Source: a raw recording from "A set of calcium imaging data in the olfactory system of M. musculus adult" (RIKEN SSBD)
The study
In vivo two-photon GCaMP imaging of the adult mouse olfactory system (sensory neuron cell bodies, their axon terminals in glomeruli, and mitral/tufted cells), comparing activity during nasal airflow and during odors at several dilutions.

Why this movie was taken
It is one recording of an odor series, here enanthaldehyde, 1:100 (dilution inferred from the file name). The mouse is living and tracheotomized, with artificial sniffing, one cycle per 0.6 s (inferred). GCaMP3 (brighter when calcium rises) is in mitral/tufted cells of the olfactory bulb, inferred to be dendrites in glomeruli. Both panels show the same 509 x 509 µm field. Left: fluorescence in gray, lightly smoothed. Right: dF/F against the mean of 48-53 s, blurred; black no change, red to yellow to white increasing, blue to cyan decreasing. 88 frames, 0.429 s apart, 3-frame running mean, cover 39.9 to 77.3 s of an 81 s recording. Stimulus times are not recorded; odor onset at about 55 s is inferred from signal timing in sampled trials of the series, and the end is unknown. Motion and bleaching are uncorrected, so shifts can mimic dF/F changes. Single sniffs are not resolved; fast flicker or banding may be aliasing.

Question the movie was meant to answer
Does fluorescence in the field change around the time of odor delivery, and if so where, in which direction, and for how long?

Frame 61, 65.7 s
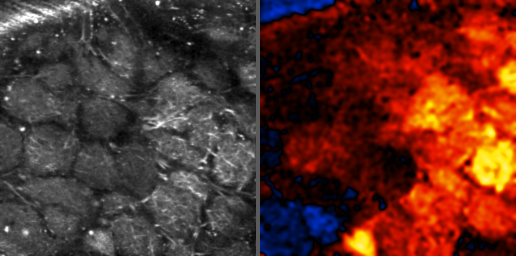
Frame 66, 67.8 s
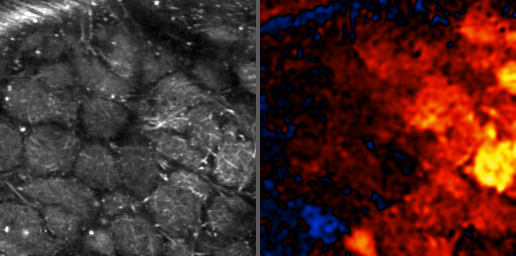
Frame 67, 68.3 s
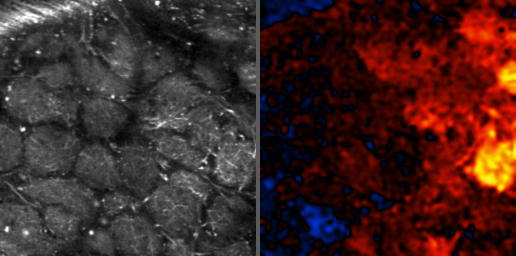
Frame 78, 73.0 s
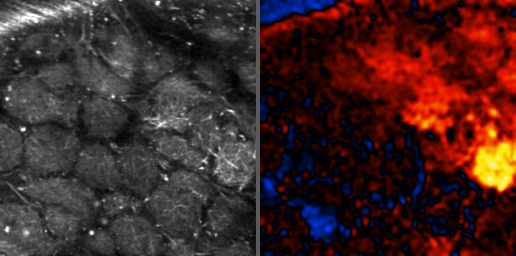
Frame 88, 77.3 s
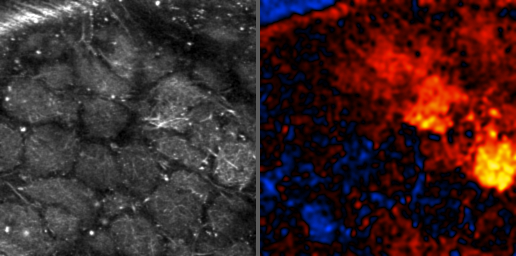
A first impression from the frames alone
One glomerulus dips when others lose their drive, then climbs back and stays strongly active. Seen: the signal dips to about 110% above reference at 68.7 s, climbs to about 150% by 72.6 s and is still about 125% at 77.3 s. Lower-margin and lower-right units are near reference by 69.1 s, and its two upper neighbours settle far lower. The notes report the recovery in a second trial. Inference: simple slow clearance of residual odor should give a monotonic decline, so dip then re-rise suggests another process: release from inhibition, relief of receptor-neuron depolarization block as odor thins, or recurrent mitral/tufted excitation. GCaMP3 decay cannot sustain this for about ten seconds.

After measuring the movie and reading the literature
Glomerulus dips at odor end, then brightens again
When the smell apparently stops, one strongly active zone of output-cell branches in a mouse's olfactory bulb, and a neighbouring zone, dim and then brighten again for seconds in both of two recordings, while most zones just fade; the cause is untested.

What cannot be tested comes first: there is no odor trace, stimulus time, axon-terminal recording or usable dilution series here, so the cause of this event stays open. What can be tested is whether it happens.

It does, in 2 of 2 trials of one field. At about 67-68 s many glomeruli lose their signal together, probably the end of odor; the bottom unit falls from +121% to +9%. The lower right-edge glomerulus drops only to +114% (68.7 s) and climbs to +150% (72.5 s). The second trial gives +110% (69.5 s) to +143% (74.7 s). The rise is 12 and 17 times the baseline variation of the same measure. It fills the glomerulus, survives registration, and occurs while adjacent tissue falls. The 3-frame running mean cannot create it.

Several results narrow the first account. Of 18 glomerular boxes, two (this one and a fan-shaped neighbour) dip and re-rise in both trials; the upper-centre one re-rises weakly, and 15 do not. In the main movie the glomerulus sinks back to its trough by 76.4 s, its final mean is below the dip, and the rise holds for only 12 of 16 window choices, against 16 of 16 in the second trial and for the fan in both. Its time courses after offset hardly match between trials (r=0.11). 'Stays strongly active' is correct; 'climbs back and stays' holds in one trial only.

The glomerulus still pulses weakly after offset at the frequency to which the artificial sniff would alias, in both trials. Late activity is therefore probably partly tied to airflow, which weighs modestly against purely recurrent excitation. But this does not single out the re-rise: three glomeruli without one carry the same ripple in both trials, and two long-active neighbours lack a significant one. Airflow without odor could produce it.

My best guess, at about 0.4, is residual enanthaldehyde acting on sensitive receptors while responsiveness recovers from adaptation, block or inhibition. Release from lateral inhibition, a faint leak, recurrent excitation and a slow state change remain possible. The phase switch towards the pre-odor phase in the fan and upper-centre glomeruli is only a hint.

The source paper was not readable, and Fig. S4 may plot these traces. The nearest paper I opened, PMC13066794, already shows glomerulus-specific mitral/tufted activity for seconds after odor; PMC8059884 shows slow post-odor glutamate input. What is left as new is the trough and re-rise within a strongly ON glomerulus: a new case of a known kind, counted in two glomeruli and two trials. Patterson 2013 could not be opened.

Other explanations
1. Release from or rebound after lateral inhibition when other glomeruli fall silent, with sustained input: about 0.25. For: the re-rise follows their collapse and clusters in space. Against: it lags by 3-6 s, and the middle and upper right-edge neighbours show none. Untested.
2. Recurrent mitral/tufted excitation without airflow input: about 0.1. For: long plateau. Against: post-offset ripple in L in both trials; but a small ripple does not exclude a large recurrent part.
3. Weak second odor pulse or leak: about 0.12. For: repeats, no odor trace. Against: bottom, lower-right and left units show no second response. Nearly indistinguishable from residual odor if faint.
4. Slow state, airflow or blood-volume fluctuation: about 0.08. For: L's shape differs between trials and reverses in the main one. Against: glomerulus-bounded, repeats.
5. Motion, focus, bleaching, saturation, averaging or aliasing: about 0.05. Against: checks; a 3-frame running mean keeps a monotonic decline monotonic; the sniff alias has a 1.5 s period. An unknown rhythm near the 2.33 Hz frame rate could alias to a slow wave, but should not be confined to two glomeruli after offset.
Slow GCaMP3 decay plus monotonic clearance alone does not give a repeated rise.

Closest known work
Nearest opened: PMC13066794 (iScience 2026, opened). Two-photon GCaMP6f of mouse mitral/tufted dendrites in glomeruli; glomerulus-specific activity persists for seconds after odor, with ON and OFF patterns anticorrelated. Same: selected glomeruli active long after odor. Differs: here the late glomeruli were also strongly ON. Left as new: the trough and re-rise within an ON glomerulus, not described in the passages read.

PMC8059884 (eNeuro 2021, opened by passages): glutamate onto mitral/tufted dendrites includes prolonged increases returning slowly after offset. Same: slow post-odor drive, at glutamate input. Differs: no trough and re-rise in the passages read.

PMC3578271 (2013, opened by passages): juxtaglomerular neurons with OFF responses. Differs: interneurons, pure OFF.

PMC4585128, PMC5951802 (opened by passages): habituation during long odor, attributed mainly to the periphery; no re-rise in the passages read.

PMC3761593 (Patterson 2013, odor afterimage): not in the open collection, possibly the closest precedent. Lecoq 2009 and Matsumoto 2009: not opened.

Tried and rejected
- Drift, focus, saturation, detector offset: rejected as cause of the re-rise.
- Running mean, excerpt and single plane: a 3-frame mean cannot turn a monotonic fall into a rise; the excerpt ends at 77.3 of 81 s, so the final course is unknown; one plane mixes several cells and neuropil.
- Uniqueness to one glomerulus: rejected.
- 'Stays recovered': rejected in the main movie, true in the second.
- Sniff ripple as a marker of re-rising glomeruli: rejected. My earlier comparison used only silenced units and was too favourable.
- Sniff aliasing as the source of the rise: rejected; wrong period, contrast negative throughout odor.
- Absolute phase over 26 s: only a hint.
- A curved dendrite and a bottom patch that looked like OFF responses: box means only decay.

